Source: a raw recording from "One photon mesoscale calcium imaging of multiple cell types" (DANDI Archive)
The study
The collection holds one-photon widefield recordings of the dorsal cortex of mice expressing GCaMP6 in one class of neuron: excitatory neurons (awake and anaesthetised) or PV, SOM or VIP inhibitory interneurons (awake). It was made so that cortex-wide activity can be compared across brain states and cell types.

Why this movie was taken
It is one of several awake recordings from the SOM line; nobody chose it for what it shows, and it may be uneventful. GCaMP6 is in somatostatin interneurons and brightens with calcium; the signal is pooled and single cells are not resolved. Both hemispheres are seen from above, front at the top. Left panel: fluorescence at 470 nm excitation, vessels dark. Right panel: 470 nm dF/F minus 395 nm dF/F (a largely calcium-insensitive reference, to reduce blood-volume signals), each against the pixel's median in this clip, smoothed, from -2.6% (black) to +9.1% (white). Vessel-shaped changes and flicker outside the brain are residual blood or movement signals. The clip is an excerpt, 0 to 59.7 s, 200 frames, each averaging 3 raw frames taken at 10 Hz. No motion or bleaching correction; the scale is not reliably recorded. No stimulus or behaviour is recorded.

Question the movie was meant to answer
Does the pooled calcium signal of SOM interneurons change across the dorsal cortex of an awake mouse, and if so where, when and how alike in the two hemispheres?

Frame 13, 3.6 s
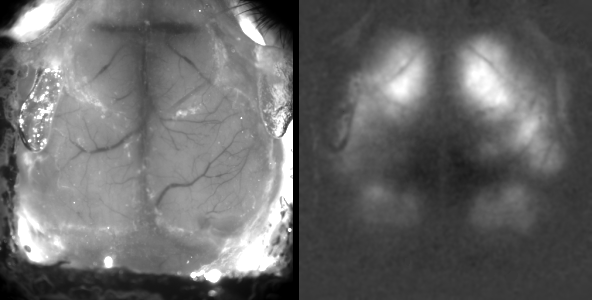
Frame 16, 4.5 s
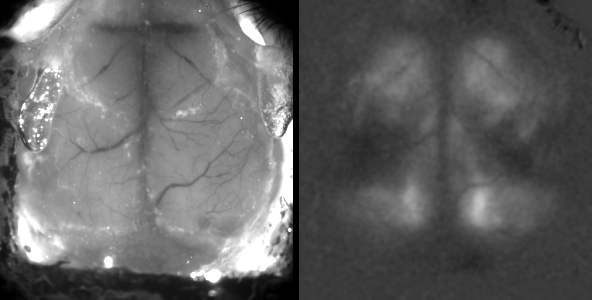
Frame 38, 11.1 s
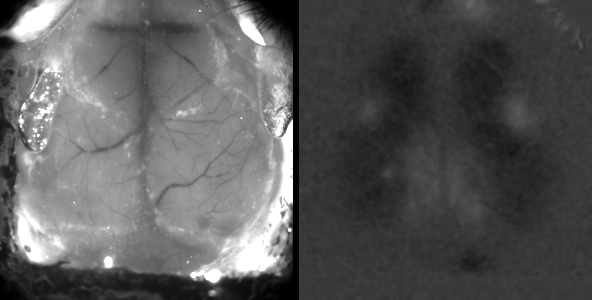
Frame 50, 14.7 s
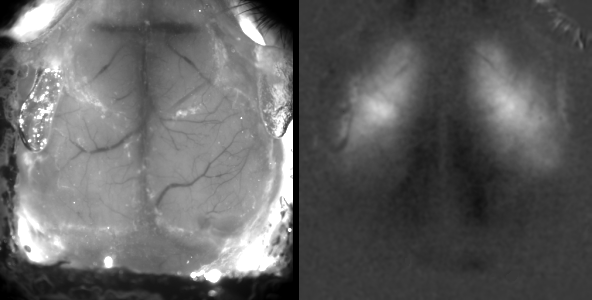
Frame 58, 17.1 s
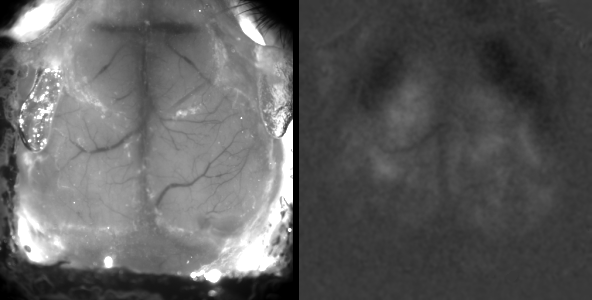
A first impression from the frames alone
Posterior SOM activity comes in two forms with opposite frontal partners. In one form, compact transverse visual patches are bright together with frontal or anterolateral cortex while the cortex between them is low (3.6-3.9, 38.7-39.0, 47.4-48.0 s). In the other, a continuous medial retrosplenial-parietal-visual territory with strips running forward along the midline is bright while anterolateral cortex is low (25.2, 36.6, 40.8, 45.9 s, and later 56.1 and 59.4 s). The notes usually treat posterior activity as one stage of a frontal-to-posterior handover, but visual cortex seems to join two different networks. At 39.0-40.8 s and 45.9-47.7 s the two forms occur within about 2 s of each other, in opposite orders. Inference: the first form may reflect visual-frontal long-range pyramidal drive, and the second a default-mode-like or movement-related state carried into SOM cells.

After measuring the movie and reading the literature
Visual-area inhibitory cells join two opposite brain-wide patterns
In one minute from one awake mouse, pooled activity of somatostatin inhibitory cells at the back of the cortex rose in two patterns: five events shared with the front or front-side cortex, and twelve spread along the midline, mostly starting with twitches of hairs near the eye while front-side cortex was falling.

What cannot be tested comes first: there is no face video, pupil or EEG, no atlas registration and no second run of this mouse, and the full contrast was absent in both other SOM mice and all three VIP mice. The claim is therefore about one minute of one mouse.

In that minute, visual-cortex somatostatin signal rises in two settings. In form A (5 of 17 events) compact bilateral visual patches brighten with frontal and/or anterolateral cortex, while parietal-retrosplenial cortex stays nearly flat. In form B (12 of 17) a continuous medial visual, parietal and retrosplenial territory with midline frontal strips brightens as anterolateral cortex falls. Anterolateral signal at the peak is positive in 5 of 5 A and negative in 11 of 12 B. Far-frontal sign is looser (4 of 5 positive, 8 of 12 negative), and midline frontal cortex does not differ. Surrogates with the same value distributions and about the same cross-spectra never matched the frame-level bimodality or the anterolateral non-overlap in 400 runs, though the event gap alone gave p=0.085.

Could processing make this? The sign is relative to each pixel's clip median, so 'low' is modest: B lies at percentiles 18-53 of anterolateral values, A at 58-91. Subtraction of 395 nm enlarges B in all 12 events, but uncorrected 470 nm keeps the split. Image shift is negligible. Averaging three raw frames limits timing to 0.3 s, and the excerpt cuts the first A event's onset. Pooled one-photon signal may include neuropil and out-of-focus light.

Hairs at the right eye margin add a behavioural trace. A hair peak precedes 10 of 12 B, but also accompanies 3 of 5 A; the forms differ at onset, where hairs are slow in 4 of 5 A. Averaging on hair peaks reproduces form B. The movement half of the reader's idea is thus supported for B here; a default-mode label and pyramidal drive are untested. Anterolateral signal falls in all 17 events, so part of the opposite sign is timing.

SOM09 shows form A well. SOM15 has large medial bouts not locked to hair movement. In both, anterolateral signal goes with the medial signal, opposite to the main movie.

The nearest opened paper, PMC10645427, ties facial-nerve spikes to retrosplenial, secondary motor and parietal association activation. Form B is most simply that facial-movement network seen through SOM cells. What remains new is its pairing with form A and the anterolateral fall, pending face video, 10 Hz full runs and the excitatory line.

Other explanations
1. One frontal-to-posterior handover seen at different phases. For: AL falls in all 17 events; pre-event AL differs (p=0.048). Against: 4 of 5 A events have parietal-RSC no higher than 1.3% in the next 1.5 s (the fifth, 39.0 s, is followed by a separate B); the surrogates with about the same cross-spectra do not reproduce the sign separation. About 20% as full account; surely contributes to the sign.
2. Haemodynamic or subtraction artefact. For: 395 nm falls in RSC in 12 of 12 B, enlarging B. Against: 470 nm alone gives the same split. About 4%; residual blood signal inside 470 nm is not excluded.
3. Motion artefact. For: B coincides with hair movement. Against: shift at most 0.02 px with a working control, smooth area-shaped maps. About 3%; out-of-plane motion not measured.
4. Blink or light change at the eye. For: the moving hairs sit at the eye margin. Against: parietal-RSC exceeds visual in 8 of 12 B. Not excluded; about 15%, and compatible with a movement link.
5. Drowsy or REM-like state. For: visual and RSP rise and motor falls in REM. Against: roughly 1 s events tied to twitches. No EEG; about 7%.
6. Quiet default-mode fluctuation. Against: B follows hair movement in 10 of 12. About 8%.

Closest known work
Nearest opened: PMC10645427. Facial motor nerve spikes in 5 awake GCaMP mice go with activation in RSP, M2 and PTA. Same: medial retrosplenial-parietal plus midline-frontal layout linked to facial movement. Differs: SOM cells not named in the passages read, nerve recording, no visual-frontal form, no stated anterolateral fall. The Fig 6D caption suggests the map is there; not viewed.
PMC9653484 (opened passages): Thy1-GCaMP6s; visual and RSP oppose motor cortex across sleep-wake states; active and quiet wake differ. Differs: excitatory line, state averages.
PMC11116703 (opened passages): ICA separates retrosplenial from visual components, RSP coactivation greatest in deep anaesthesia.
PMC8385384 (opened passages): flow display method; no result on this in what was read.
PMC8285666 (abstract only): task-evoked transient drop in orofacial sensorimotor cortex.
Mohajerani 2013 spontaneous motifs (seen only as a reference): a lead, not opened.
Left as new: the pairing of the two forms in SOM signal, with the AL sign difference, in one clip.

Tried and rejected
- Simple correlation of visual with front is about 0.1; joint regression needed.
- Across 17 events the P/V ratio does not track peak hair speed (rho 0.06, p=0.81), nor far-frontal level (rho -0.24, p=0.36). Only onset-aligned hair speed separates forms, a post hoc window.
- Event-level gap against surrogates p=0.085.
- Stricter hair detection (12 peaks, 11 used): P still beyond all shifts, AL p=0.069, front p=0.053.
- AL rises rather than falls at 2 of 18 hair peaks (1.5, 6.6 s).
- Mean hair-corner brightness dropped for high-pass hair speed.
- Other mice: no usable moving hairs in SOM09, VIP15, VIP06; SOM15 no medial rise with hairs (-0.50, p=0.38); VIP13 small V and P rise (p=0.037, 0.048), no AL fall.
- SOM09 event angle vs AL rho -0.45, p=0.145; front -0.55, p=0.067.

